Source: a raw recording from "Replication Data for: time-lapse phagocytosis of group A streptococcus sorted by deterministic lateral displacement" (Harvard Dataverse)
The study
The authors sorted heat-killed group A Streptococcus by cluster size in a microfluidic deterministic lateral displacement device, then filmed human neutrophils with a small fraction (singlets, doublets, clusters up to about 10 µm) or a large-cluster fraction.

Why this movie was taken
It is one of two large-cluster fields (over about 10 µm); two small-fraction fields are the comparison, and there is no bacteria-free control. Bacteria settled on a coated coverslip, live neutrophils were added, and imaging began about 30 min later at 37 °C, 5% CO2; no later stimulus is recorded. Grey: DIC. Green: bacteria (Oregon Green 488, not a viability reporter). Blue: nuclear stain (Hoechst 33342); bright bacteria may show faintly in it. Channel identities are inferred from the images. Widefield, one plane, one panel cropped by the authors; 95 frames, one every 2 min, 0 to 188 min; 0.243 µm per pixel, about 243 µm across. Fluorescence is smoothed and background-subtracted, with fixed contrast; bright pixels may clip. There is no bleach or drift correction, and brightness cannot be compared with the small-fraction movies. Overlap does not distinguish attached from internalised bacteria.

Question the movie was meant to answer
How, if at all, do neutrophils interact with large bacterial clusters over time, and do the cells or the bacterial signal change?

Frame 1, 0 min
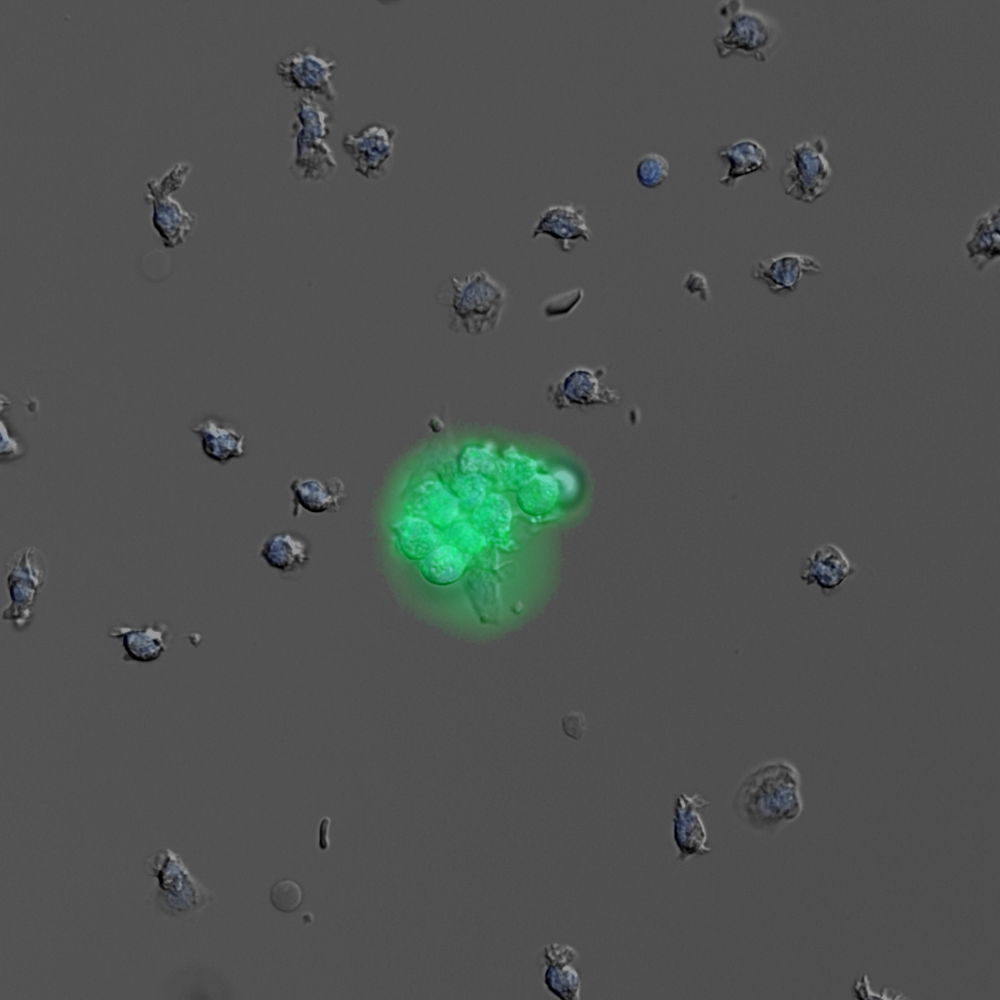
Neutrophils hunt microbes by crawling: actin pushes out a ruffled front, myosin contracts the rear, and receptors for bacterial products, complement fragments and neighbours' leukotriene B4 steer them. They normally engulf what they catch, but a bacterial cluster as wide as a neutrophil or wider may defeat a single cell. In other systems such targets provoke swarming, piecemeal uptake, frustrated phagocytosis or extracellular traps. Because these streptococci are heat-killed, they cannot grow or make new toxin, so the movie probes how neutrophils handle target size and surface.

The response is already under way after about 30 min together. Roughly eight to ten neutrophils, many rounded, are packed into an aggregate about 45 µm across around the Oregon Green-labelled bacteria, the only obvious bacterial deposit here. They were probably recruited, though chance landing and adhesion could contribute. Out-of-focus glow spreads over the cells, so the cluster's true edge, and whether any bacteria are inside cells, cannot be read.

Elsewhere, some twenty neutrophils lie singly, many with ruffles or elongated, polarised bodies, which suggests they are activated and able to migrate. One smooth, round cell with evenly filled Hoechst staining may be a lymphocyte or a dying neutrophil; the unstained discs and rods are probably residual red cells, some edge-on.

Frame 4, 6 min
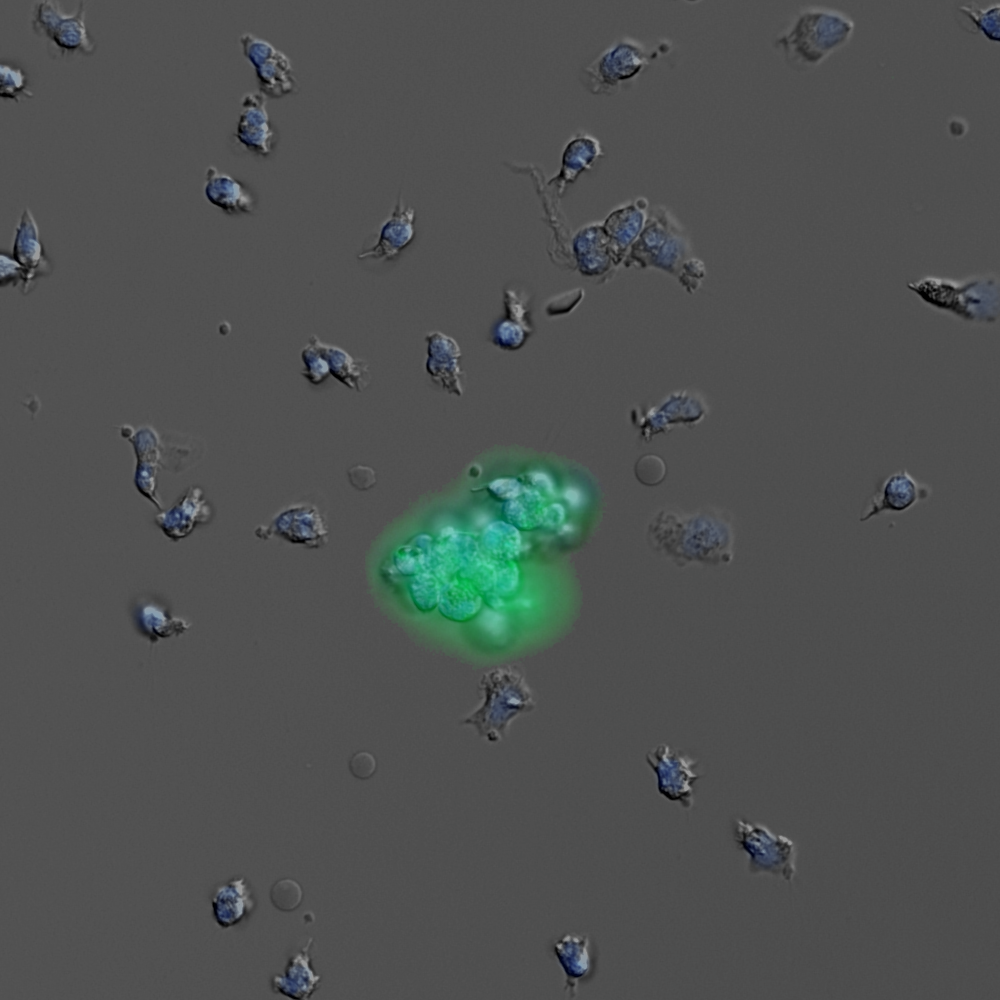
The neutrophil aggregate is being remodelled and has probably gained cells. After little change at 2 min, several ruffled neutrophils lie against different sides of it at 4 min. By 6 min roughly a dozen or more bodies are packed together, including new elongated ones at the edge and blurred ones that suggest cells piling above the focal plane. This favours continuing recruitment and adhesion, although cells touching the edge may also leave. Hoechst-stained nuclei now show better through the Oregon Green glow. Free neutrophils are brightening in Hoechst too, so the dye is probably still entering cells, and with the glow already dimming this is no sign of uptake.

The free neutrophils are highly motile: they form fronts and narrow tails, and almost none keeps its place for 2 min. Because some red cells also move, fluid flow may contribute. Their headings are mixed, so chemotaxis toward the bacteria is unproven. Three neutrophils gather away from the bacteria, beside a long strand that is probably trailing membrane; it has no clear Hoechst signal to suggest released DNA.

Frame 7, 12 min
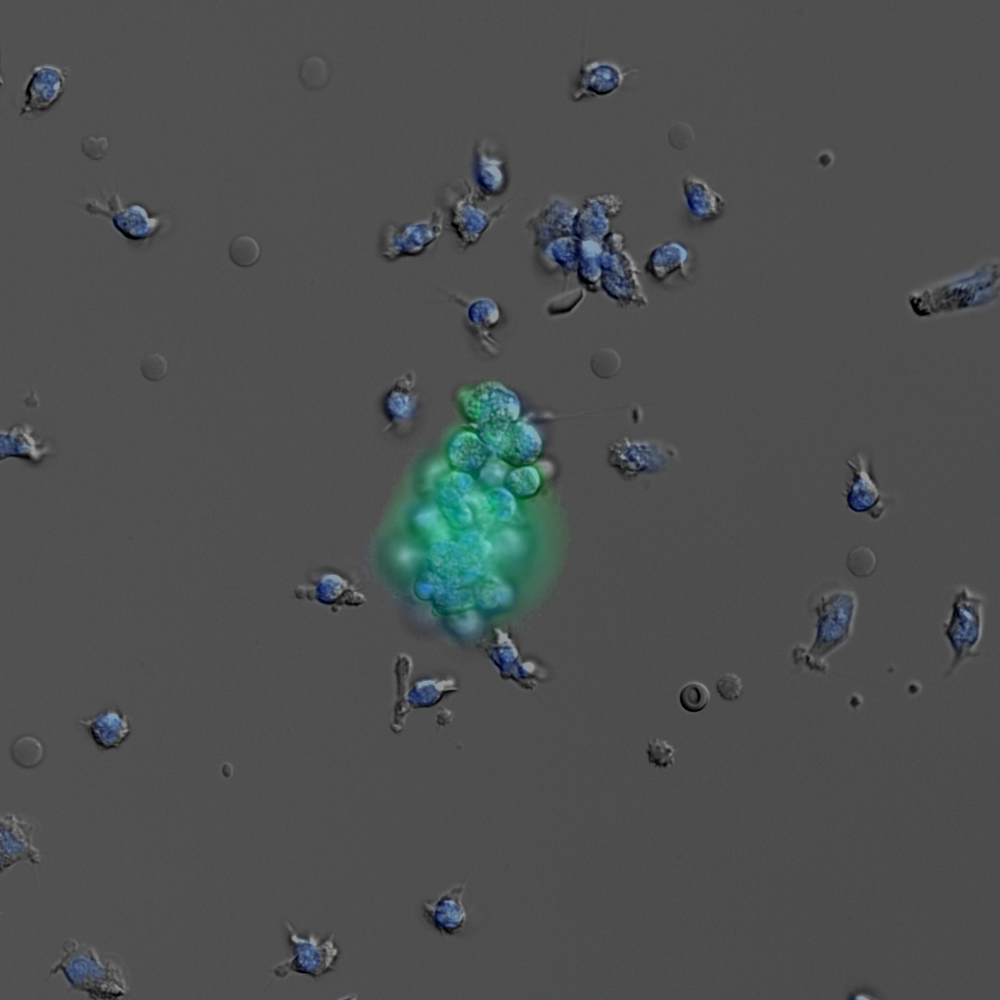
The neutrophils around the bacteria are reshaping their aggregate and probably still recruiting. Its side lobe swings round step by step into a column of rounded, granular cells, giving an aggregate about 60 µm long with roughly fifteen or more bodies. Pulling by adherent cells could do this, though flow could also shift a loosely anchored mass.

One arrival is fairly well supported: a neutrophil elongates beside a small fixed particle at 8 min, reaches the aggregate's edge by 10 min, and by 12 min only a thin strand links particle and aggregate, probably a membrane tether it drew out.

The Oregon Green glow has dropped to roughly a third of its starting total within 12 min, and some cells in the column carry signal at their rims or over the cytoplasm. This could mean that bacteria are being spread among cells, but redistribution alone should not lower the total so steeply. Acid quenching after uptake, bleaching, defocus or overlying cells could also dim it.

The bacteria-free gathering grows from three neutrophils to about six. Neighbour-to-neighbour signalling, such as leukotriene B4, or adhesion might explain this, so clustering alone does not prove a response to bacteria.

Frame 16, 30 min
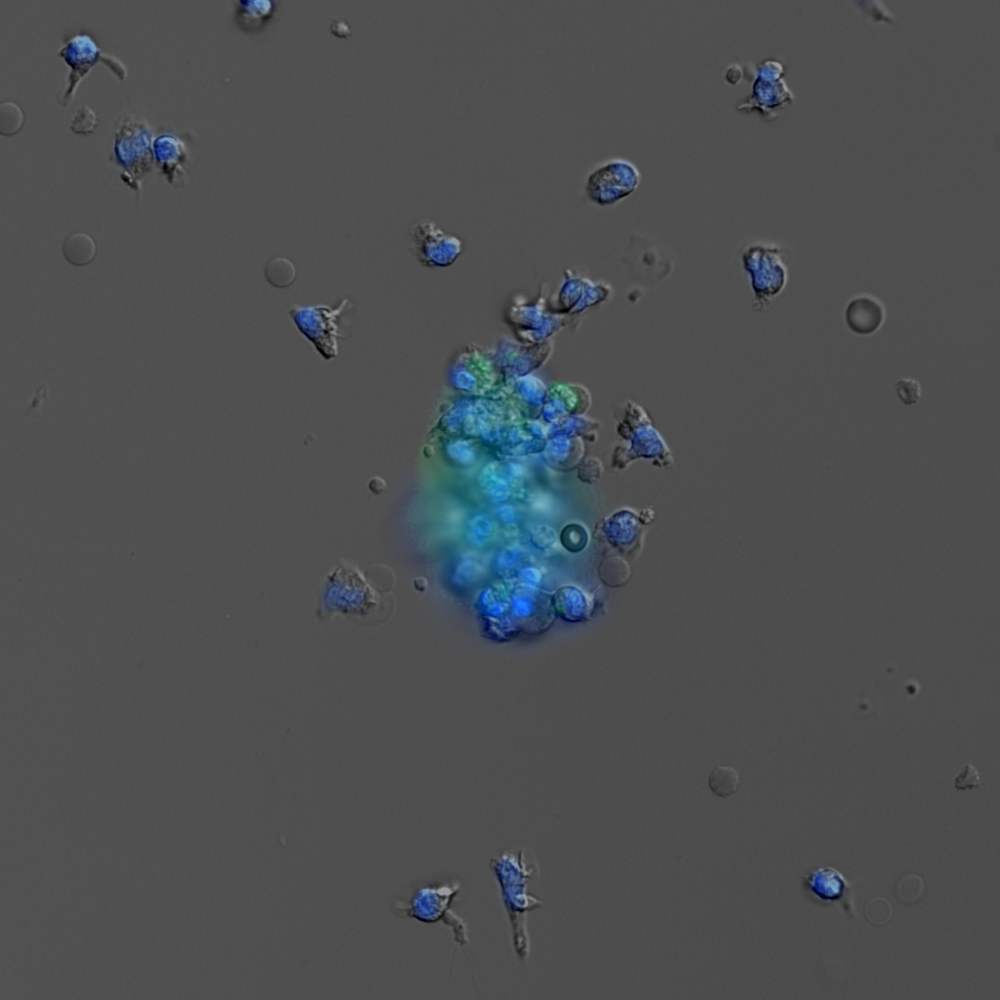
The neutrophils keep building the aggregate around the bacteria, now about 70 µm long. One neutrophil presses against its upper end at 16-20 min, and a short file of cells touching its lower flank at 20 min is no longer separate by 24 min, so these probably joined. Free neutrophils fall from about thirty to seventeen, both above and below the aggregate, which fits recruitment, although cells also leave the field.

The bacteria-free gathering breaks up by about 20 min, so its contacts were transient. The larger aggregate persists, suggesting that bacteria, or signals from cells engaging them, sustain adhesion there.

The Oregon Green total keeps falling, to roughly a tenth of the start, while individual cells at the upper end and right edge show speckled signal matching their outlines. Bleaching is unlikely to explain all of this: settled bacteria in the small-fraction fields lose only about a tenth over a similar time, if exposures were alike. Loss into acidic phagosomes is attractive, and the speckled cells strengthen the case for neutrophils stripping off and engulfing pieces, but attached fragments would look similar and defocus contributes. A few compact, bright Hoechst spots at the lower end might be condensing nuclei or overlapping ones; no released DNA is evident.

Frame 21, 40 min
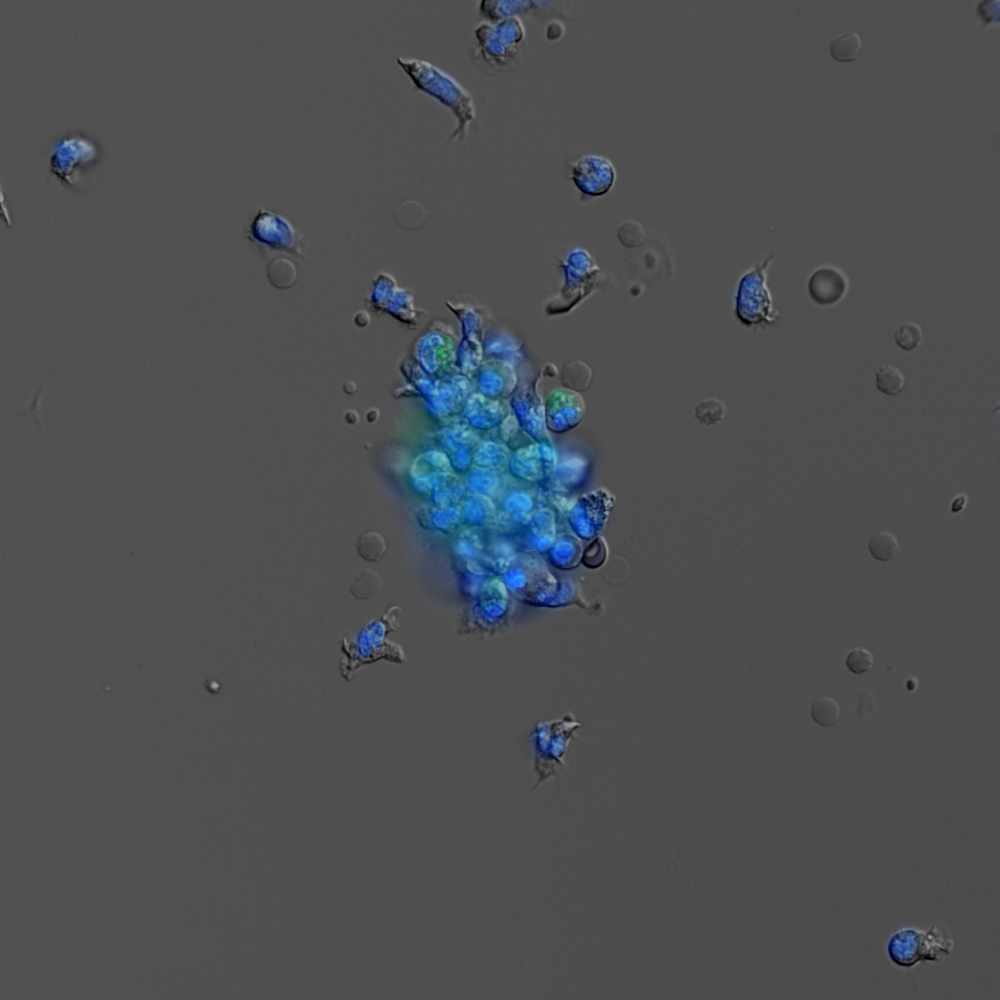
The neutrophils are consolidating around the bacteria. The aggregate now reaches about 80 µm, and its formerly blurred lower half resolves into packed, rounded cells, with perhaps thirty bodies visible overall. The pile may be spreading and settling onto the coverslip as cells pull on one another, but a focus shift could also reveal cells already there, so this is not a count of arrivals. Recruitment probably continues: a pear-shaped neutrophil touches the upper edge at 38 min, and a similar elongated cell lies wedged there at 40 min. Free neutrophils drop from about seventeen to thirteen, though some cross the field borders.

The best uptake candidate is a neutrophil at the upper right edge. It rounds up, stands clear of its neighbours by 34 min and barely moves, while speckled Oregon Green stays within its outline beside the nucleus. Its persistent signal while the diffuse glow fades makes uniform bleaching a poor sole explanation and favours redistribution or a focus change. Bacteria stuck to its surface remain possible.

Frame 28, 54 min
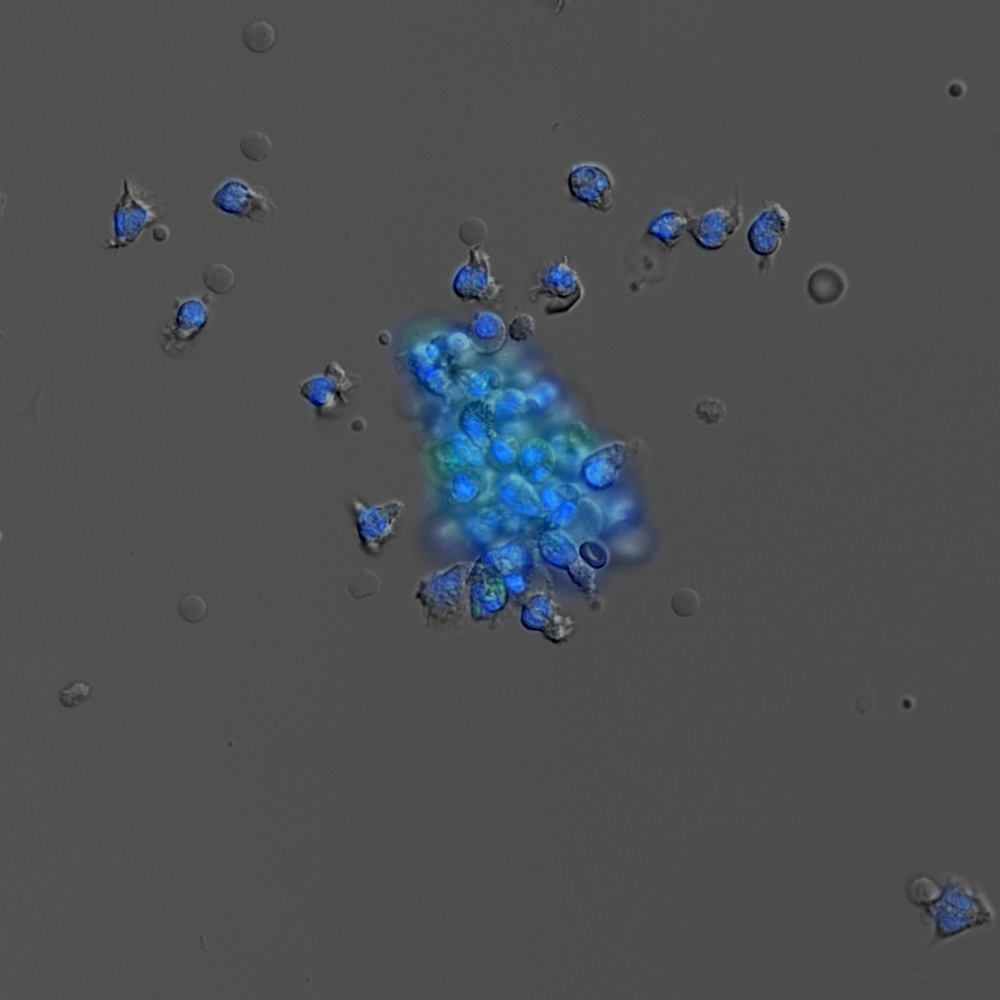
The neutrophil aggregate stays about 80 µm long while its members turn over. Recruitment is now clearer: one neutrophil below it first wanders away, then turns back after 44 min, covers roughly 45 µm and reaches the lower edge by 52 min. That fits guidance by bacterial or neutrophil signals, though one track cannot exclude chance. Two cells at the lower left edge at 42 min are not separate by 44 min, so they probably joined. Traffic probably also runs outward: a neutrophil at the left margin at 52 min, still joined to the pile by a thin process, seems to stand free by 54 min with a small Oregon Green speck on the side facing the pile. It may be carrying bacteria, inside or attached. Free cells hold at about twelve, some having crossed the field borders.

The uptake candidate keeps its Oregon Green until 52 min, then is no longer distinct, perhaps drawn into the pile or out of focus. A neutrophil at the lower end keeps speckled signal throughout, favouring stable retention, inside or attached.

At the upper end, a smooth, pale cell with a compact, round nucleus scarcely moves from 48 min. It may be swelling and dying, but could be another leukocyte; no released DNA is evident.

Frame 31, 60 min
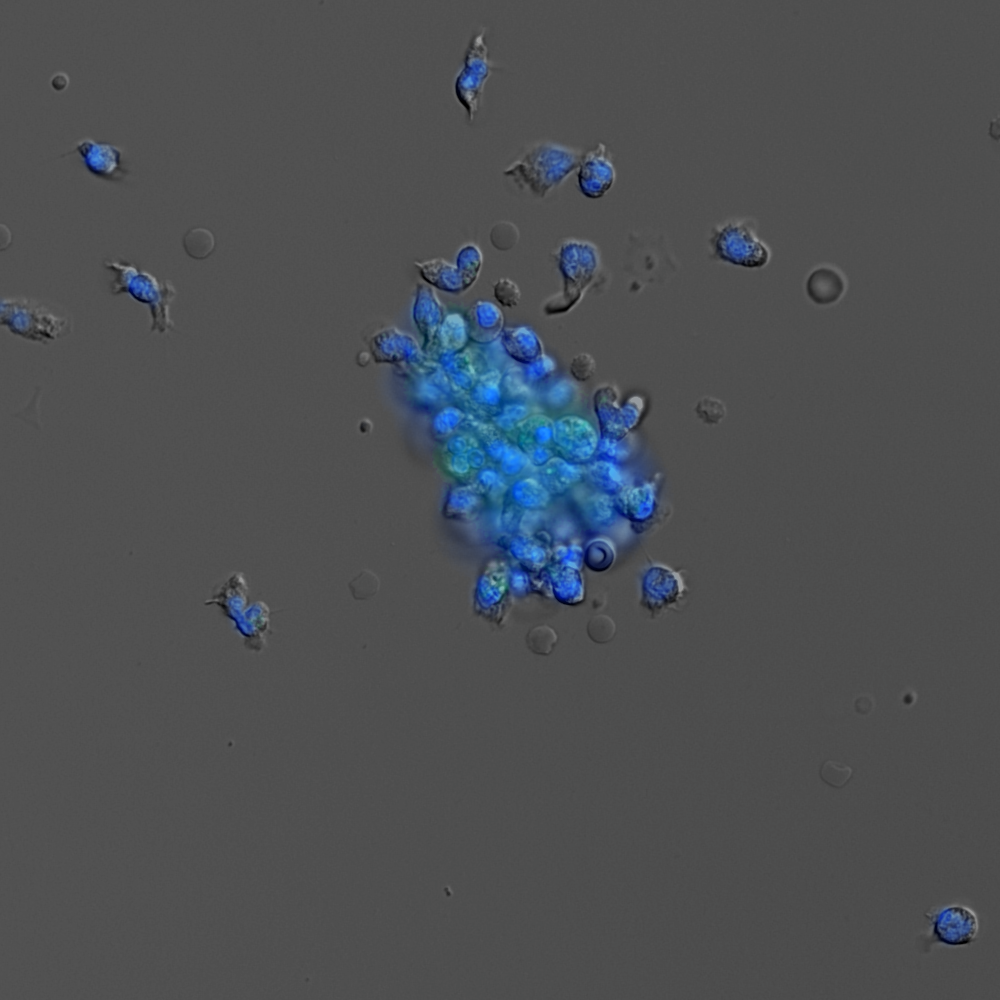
The neutrophil aggregate is exchanging cells with its surroundings while staying about 80 µm long. Two neutrophils converge on its upper left corner at 58 min and lie against it by 60 min, and another probably reaches the right flank. Meanwhile the ruffled cell at the lower left edge pulls free by 56 min and seems to return by 60 min, so adhesion at the rim is reversible.

One free neutrophil left of the aggregate ends roughly 40 µm from where it was at 54 min, carrying small Oregon Green specks. It is probably the cell that stood free of the left margin at 54 min with a speck already on it, so this may be a first neutrophil carrying bacteria away. Cells move far between frames, so its identity is not certain, and the specks may be inside or attached.

A large, rounded cell with speckled signal sharpens in the right half from 56 min and holds its place. It may be the lost uptake candidate, which would favour a focus change over loss of signal. The pale cell keeps its outline and compact nucleus, showing no further progression toward rupture.

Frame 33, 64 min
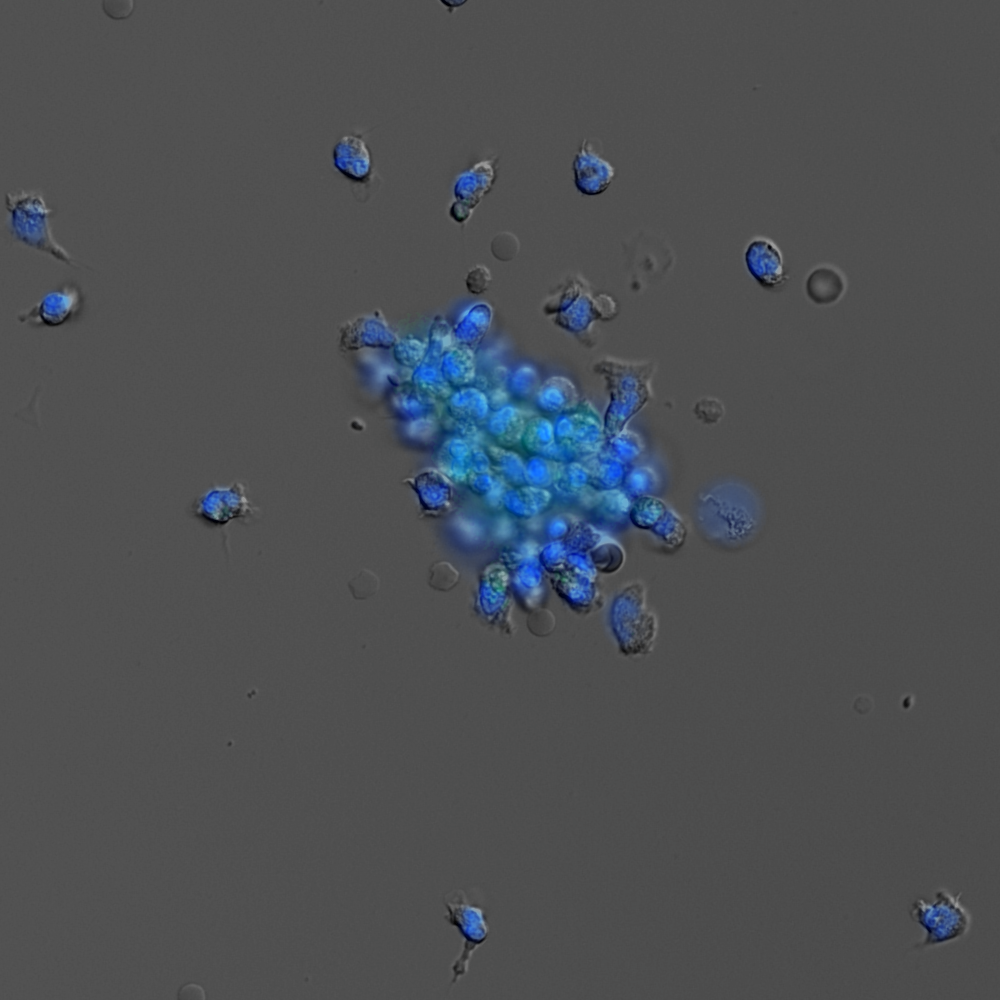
The neutrophil aggregate holds at about 80 µm while its rim stays mobile. On the right flank, one neutrophil flattens against the pile at 62 min, then by 64 min spreads its broad front outward while its narrow end still touches. This suggests it is pulling away, though it could turn back. Another at the lower right keeps crawling nearby without joining, so being close does not commit a cell. The large, rounded cell with speckled Oregon Green holds its place and signal, and a smaller speckled cell is now clearer at the right edge, consistent with stable retention, inside or attached.

A new swollen, round body, about 15 µm wide, lies right of the aggregate at 64 min, with faint Hoechst throughout and granular remnants. It is probably a dead or dying cell with dispersed chromatin, by necrosis or a trap-like death. It was absent there at 62 min, when a faint Hoechst glow touched the right border, so it may have drifted in; its death cannot be tied to the bacteria.

